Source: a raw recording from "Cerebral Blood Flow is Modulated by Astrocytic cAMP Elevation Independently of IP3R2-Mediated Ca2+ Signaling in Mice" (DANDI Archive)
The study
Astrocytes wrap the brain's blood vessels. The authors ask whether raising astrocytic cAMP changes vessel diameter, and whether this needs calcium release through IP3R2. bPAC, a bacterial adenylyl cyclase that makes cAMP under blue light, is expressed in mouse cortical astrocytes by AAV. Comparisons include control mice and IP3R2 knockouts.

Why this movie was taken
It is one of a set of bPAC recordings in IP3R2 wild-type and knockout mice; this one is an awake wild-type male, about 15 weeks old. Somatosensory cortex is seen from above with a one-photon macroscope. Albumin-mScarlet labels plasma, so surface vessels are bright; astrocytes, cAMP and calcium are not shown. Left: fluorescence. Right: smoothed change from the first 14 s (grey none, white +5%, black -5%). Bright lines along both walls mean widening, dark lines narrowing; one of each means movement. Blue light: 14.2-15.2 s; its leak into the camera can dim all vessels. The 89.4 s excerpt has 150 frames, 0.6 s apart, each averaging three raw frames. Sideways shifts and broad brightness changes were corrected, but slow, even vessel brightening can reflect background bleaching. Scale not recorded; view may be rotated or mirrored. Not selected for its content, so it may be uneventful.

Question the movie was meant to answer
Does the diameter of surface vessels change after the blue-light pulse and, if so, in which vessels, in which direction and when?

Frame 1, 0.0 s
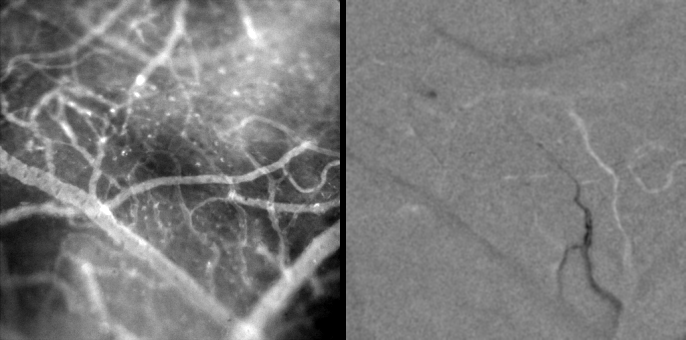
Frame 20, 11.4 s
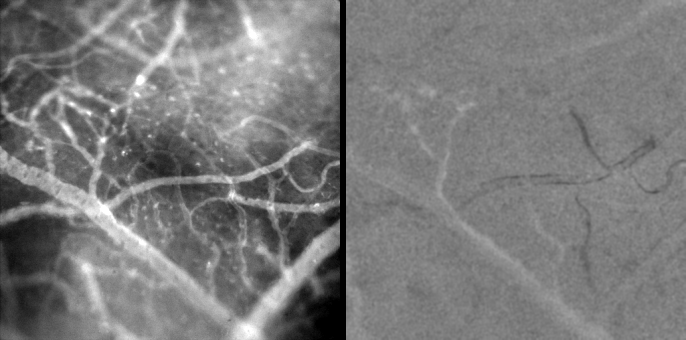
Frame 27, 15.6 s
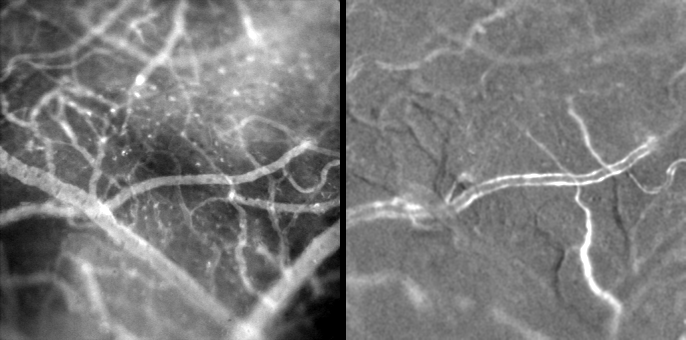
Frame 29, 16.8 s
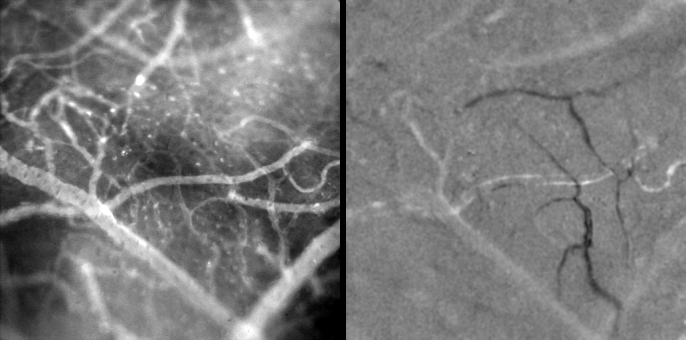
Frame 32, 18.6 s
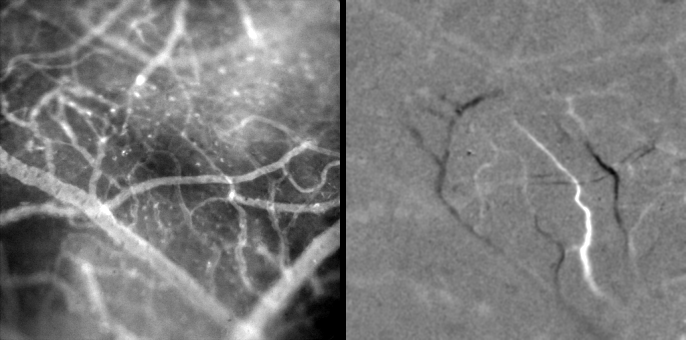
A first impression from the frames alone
A venule switches repeatedly between plasma-rich and red-cell-rich filling. Frames: nearly the whole length flips sign, often within one or two frames (bright 15.6, dark 16.8, bright 18.6, dark 19.8, bright 30.0, dark 31.2, bright 33.0, dark 33.6 s). Fronts start upstream and empty at the confluence. Notes report little width change, so content is the likelier cause. Before the pulse one bright phase spans about 4.8-10.2 s; afterwards many reversals take 1-3 s. Knowledge: uneven red-cell partitioning at branches makes haematocrit fluctuate. Inference: the upstream network may act as a switch between competing feeders, with switching perhaps hastened by arterial swings. Sampling at 0.6 s may alias faster cycles.

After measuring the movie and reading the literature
Small brain vein carries alternating plasma-rich, cell-rich packets
In one awake mouse, a small surface vein of the brain brightened and dimmed 24 times in 90 seconds, before as well as after the light pulse, most likely because plasma-rich and red-cell-rich blood took turns flowing down it.

What is untested comes first: no red-cell label, flow speed, breathing trace or unlit control exists here, so the cause is inference. What is seen is one venule in one movie.

That venule really flips. Its core swings from -3% to +4.5%, against frame noise near 0.1%. It brightened 24 times; in 24 of 24 bright events and 18 of 24 dark events the change reached the lower venule after the feeder, compared with 56% at random frames. Delay grows smoothly along 245 px, alike in both halves. Only 1 of 24 bright peaks was clearly wider than its neighbouring trough, and 7 were narrower. The change is a single central ridge, unlike the paired wall lines of the artery. Since only plasma is labelled, the natural reading is alternating plasma-rich and cell-rich packets.

Two parts of the first reading fail. The long bright phase at 4.8-10.2 s contains a deep dark phase at 8.4 s. Light does not clearly hasten switching: median intervals are 3.0 s before, 3.0 s at 15-48 s, 4.2 s later.

The proposed local switch is not the best account either: both phases already exist in the visible feeder. Nine of nine sampled neighbouring sites are phase-linked, some opposite, but they were picked from a correlation map. Intervals are more regular than AR(1) noise (CV 0.32, p 0.002), though the period wanders.

Two measurements cut against a simple story. Artery width does not time the flips (|r| 0.16, null 0.22), yet the slow amplitude follows arterial swings (0.75, null 0.49), partly supporting the first reader's arterial influence. A sharpness index in quiet pixels correlates at 0.35 (null 0.21), one frame after the venule and not at zero lag; focus is unlikely, not excluded.

Processing: averaging three raw 5 Hz frames could alias breathing or heartbeat and hides faster flips, but would not easily make fronts that move over several frames. Dividing out broad brightness could add weak opposite signals around the venule, so the antiphase values may be inflated. The excerpt leaves only 14 s of baseline.

The strong form is absent in 5 of 5 other movies. Weaker flicker is seen in 4 of 5, including a knockout; one is unclear. This looks like ordinary venous haemodynamics, unusually visible.

The source paper could not be read; the record is silent. Nearest opened work shows second-scale haematocrit variation in rat retina; respiration-band venular flow is also known. New is only the travelling, 3-4 s form in a pial venule of awake cortex.

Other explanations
(a) Local switch between visible feeders: visible feeder carries both phases, so the visible junction is not the switch; a deeper junction is possible, and antiphase side branches (-0.72; frames 13, 18, 27) show shifting partition inside the tree. ~0.2.
(b) Arterial vasomotion sets each flip: artery-V1 |r| at most 0.16 over +-6 s, below the 0.22 null; artery spectrum peaks at 0.09 Hz. Against this dismissal: amplitude envelopes do correlate, 0.75 vs null 0.49, and coherence is 0.33 at 0.21 Hz and 0.54 at 0.42 Hz. So arterial swings may scale the packets, as the first reader suspected, but do not time them linearly. Timing ~0.15.
(c) Self-sustained haematocrit oscillation (PMC9270315): compatible, untested. ~0.2.
(d) Breathing, heartbeat or animal movement, real or aliased: moving fronts over several frames argue against a pure alias; a real effect on venous flow cannot be excluded. ~0.2.
(e) Focus or diameter: sharpness index 0.35 (null 0.21) after V1, 0.05 at zero lag; its range (5.50-5.81) is smaller than a 0.7 px blur gives (5.67 to 5.24). It may pick up residual vessel contrast, so focus is made unlikely, not excluded. Uniform focus shift cannot give ordered fronts. ~0.05.
(f) Light/cAMP hastens switching: not supported. ~0.05.

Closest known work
Nearest: PMC10622421 (opened, passages): labelled red cells in rat retina; red-cell counts vary over time and space within 30 s. Same: haematocrit varies within seconds in living neural microvessels. What is left as new: travelling, roughly 3-4 s packets in a pial venule of awake mouse cortex, seen in one venule. Others opened as passages: PMC5622169, rat pial venules, 0.15-0.5 Hz is their largest flow component, attributed to respiration; same band, but flow not content. PMC12361817, awake mouse speckle, 0.05-0.25 Hz strongest in arterial walls, weakest in veins, reaching veins after 0.33 s; differs in measuring flow. PMC9270315, theory of haematocrit oscillation; cites Kiani 1994 and Kimura 1996 (not opened). PMC6750893, mouse cortex, red cells create haematocrit heterogeneity; temporal fluctuation little known. PMC9606131, the plasma label; red cells are dark gaps in capillaries.

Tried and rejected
Light-hastened switching. Linear arterial timing. Sideways movement. Width change. First sharpness index (0.65) rejected as contaminated by vessels; the quiet-pixel version still gave 0.35 and is reported. The 0.2-0.42 Hz map of all movies not used as repetition: artery walls contribute. First centreline test crashed, rerun. Brightness was not converted to haematocrit. Not runnable: red-cell fraction, velocity, physiology, unlit controls, raw 5 Hz frames.

